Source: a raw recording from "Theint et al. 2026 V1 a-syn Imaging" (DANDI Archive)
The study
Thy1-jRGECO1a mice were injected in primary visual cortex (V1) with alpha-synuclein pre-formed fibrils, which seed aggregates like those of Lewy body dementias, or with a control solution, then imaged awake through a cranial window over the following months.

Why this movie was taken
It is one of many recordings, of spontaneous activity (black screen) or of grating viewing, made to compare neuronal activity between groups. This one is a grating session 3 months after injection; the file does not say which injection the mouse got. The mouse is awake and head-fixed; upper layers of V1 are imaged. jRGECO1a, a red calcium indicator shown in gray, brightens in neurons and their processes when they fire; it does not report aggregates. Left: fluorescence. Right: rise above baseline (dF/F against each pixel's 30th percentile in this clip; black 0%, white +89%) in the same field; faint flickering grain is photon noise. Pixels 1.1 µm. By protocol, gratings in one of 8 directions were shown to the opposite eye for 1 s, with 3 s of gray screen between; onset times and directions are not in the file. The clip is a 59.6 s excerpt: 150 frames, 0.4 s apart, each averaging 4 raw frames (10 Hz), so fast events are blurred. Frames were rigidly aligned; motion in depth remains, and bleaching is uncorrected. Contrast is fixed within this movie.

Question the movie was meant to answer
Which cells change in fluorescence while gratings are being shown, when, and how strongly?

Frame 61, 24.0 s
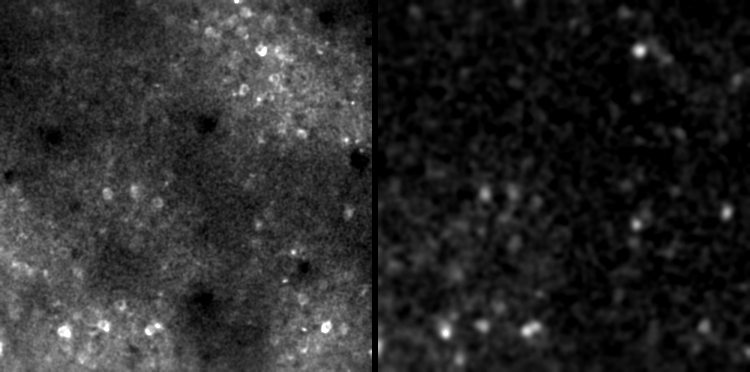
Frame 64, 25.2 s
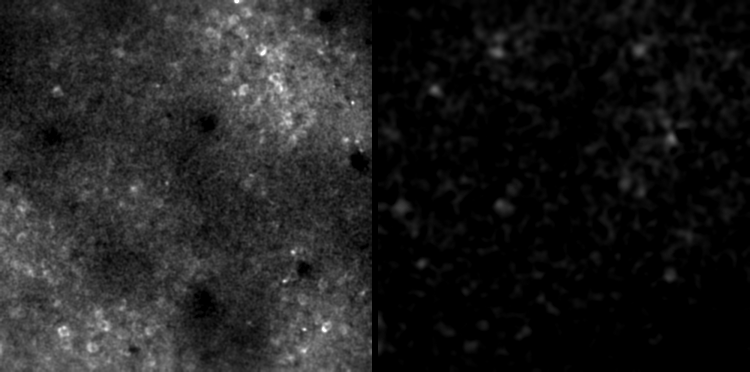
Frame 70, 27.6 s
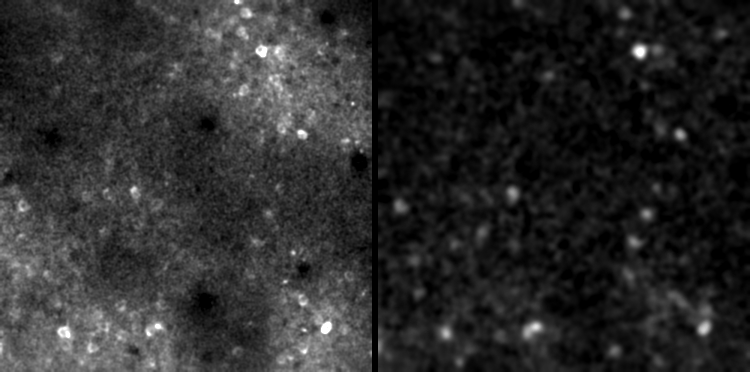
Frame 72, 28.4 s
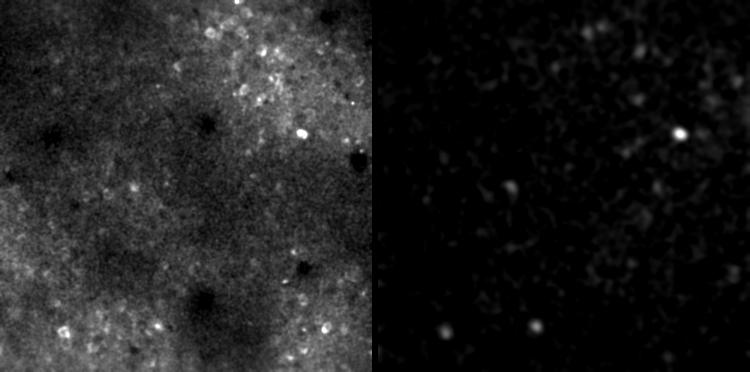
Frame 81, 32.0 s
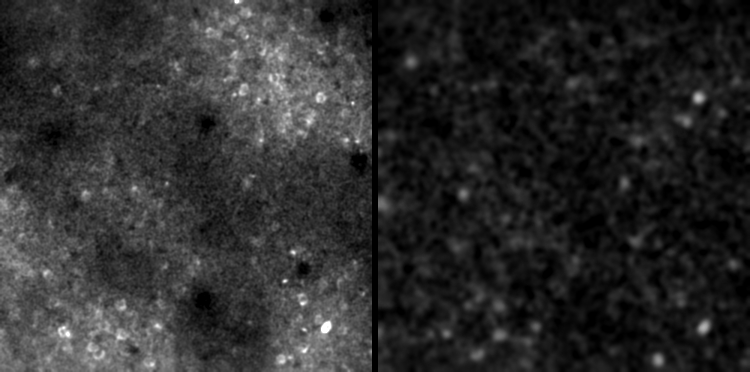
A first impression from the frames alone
One neuron repeatedly fires about a second before the group recruitments, often almost alone. The contact sheets and notes place this neuron's bursts at about 23.2, 27.2-28.4, 35.2, 38.4-38.8, 42.8, 46.8, 50.8 and 58.4 s. Most begin at 2.4-3.2 s of the clip's 4 s cycle, and from 38.4 to 50.8 s they recur every 4.0-4.4 s. The looser groups (23.6, 27.6, 36.0, 48 s) come 0.4-1.2 s later, and at 38.8, 46.8 and 50.8 s the cell is nearly alone. Inference: it may be an early visual responder with later followers, a late response to the previous grating, or a cell that anticipates a regular stimulus. The notes describe these bursts one by one and do not report the repeated lead. Against this, it also fires at other phases (6.0, 30.0-31.6, 33.2-34.0 s).

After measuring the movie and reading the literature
Likely an ordinary grating responder, not anticipation
One mouse visual-cortex neuron seemed to fire ahead of its neighbours, but faint stray light, probably from the stimulus screen, suggests that it mostly fires while the pattern is on, when many neighbours go quiet, and that the neighbours return as the pattern ends.

The test that would settle this, alignment to the stimulus log, cannot be run. What follows rests on a clock inferred from stray light.

One neuron at the lower edge of the bright upper-right region fires near the same point of the 4 s cycle: 15 of 17 half-rises fall at 2.0-3.2 s, and its locking is strong (F=6.0, p=0.0002). The reported bursts are there, and none of 74 other active cells exceeds 30% at 38.8, 46.8 and 50.8 s. Motion, focus and neuropil do not explain it. Its lead is an average effect, +0.8 s; only 7 of 14 large recruitments follow it by 0.4-1.2 s, not above chance.

Dark vessel pixels brighten briefly in each cycle in three of three grating movies and in none of three black-screen movies. In this clip the light spans 2.0-3.6 s. I infer that it is the monitor during the 1 s grating. Most of the cell's rises begin in this window, so an ordinary grating response is the best reading. The fit is not perfect. The strongest light comes at 2.8 s, rises correlate with light better one frame early than late, and the faint foot of 7 of 17 transients precedes the window. Anticipation is therefore unlikely but not excluded.

The same field was imaged with a black screen. There the cell fires without the 4 s rhythm or the 0.8 s lead, which speaks against a fixed pacemaker or leader.

The apparent lead has a simple partner. In this mouse 22 of 74 active cells fall and 4 rise during the light, and activity returns as the light ends. That result holds after subtracting the light and among all 467 ROIs (76 lower, 31 higher). It is weak in mouse 901 and balanced in mouse 308. How the suppression arises is untested, and the injection is unknown, so no disease claim follows. A trial-by-trial lead survives removal of the cycle mean; the cell was selected for leading, so I give it little weight.

Averaging four raw frames limits timing to 0.4 s and could hide the order of grating and response. The excerpt covers 15 cycles. Display saturation lowers peaks. None of these would create locking that vanishes in the dark.

The nearest work I opened, PMC13496207, describes stimulus-activated and stimulus-inhibited visual neurons with non-predictive ramps. Nothing new is established beyond one example. The source paper could not be opened.

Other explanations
Anticipation of a regular stimulus (about 10%). For: the early-side asymmetry and the 7 of 17 early feet above. Against: 15 of 17 half-rises are inside the light window; suppression of other cells begins at the same frames; no omitted or jittered gratings exist here, so it is untested, not excluded.
Late or OFF response to the previous grating (about 6%). It needs 2.4 s or more after the light ends; possible if the light marks something other than the grating, which is untested.
Intrinsic rhythm or leader of followers (about 4%). Against: no 4 s power and no 0.8 s lead in the dark. For: with the cycle mean removed, a lead remains (r=0.36 at +0.8 s), and the observed lead exceeds all 14 whole-cycle shifts. The cell was chosen for leading and ranks first or second of 76; shared trial-to-trial drive is enough (inference).
Motion, focus, neuropil or leak artefact (about 2%): checks.

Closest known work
Nearest: PMC13496207 (opened in passages). Passive awake mice have stimulus-activated and stimulus-inhibited (ramping) neurons in visual and parietal cortex, argued to be stimulus-evoked and not predictive. Same: both kinds of cell under regular stimuli. Differs: brief audiovisual stimuli and known times. Left as new: nothing established beyond one example cell in this dataset.
PMC10849505 (opened in passages): V1 layer 2/3 cells ramping in gray before the next sequence, present before training; bears on the anticipation rival.
PMC4537103 (opened in passages): early and long-delayed V1 responses to 17-50 ms grating flashes; resembles the later groups.
PMC6181368 (opened in passages): Thy1-jRGECO1a V1 responses to drifting gratings in 8 directions; the ordinary response type.
PMC8643497 (opened in passages): cortical alpha-synuclein imaging; passages returned give no visual timing.

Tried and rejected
Thresholded onset counts as a clock: noisy. Whole-field and neuropil mean as a clock: not significantly locked here (p=0.21, 0.22). A common start of stimulation across recordings: unproven and not used. A 32 s repeat of 8 directions: no unique peak (0.079, third after 12 and 36 s). Leak as source of cell locking: subtracting one or two times the light barely changes this movie and mouse 308, but cuts mouse 901's locked cells from 9 to 7 and 6. In mouse 901 the all-ROI suppression count (24 of 604) is below its chance limit of 42.

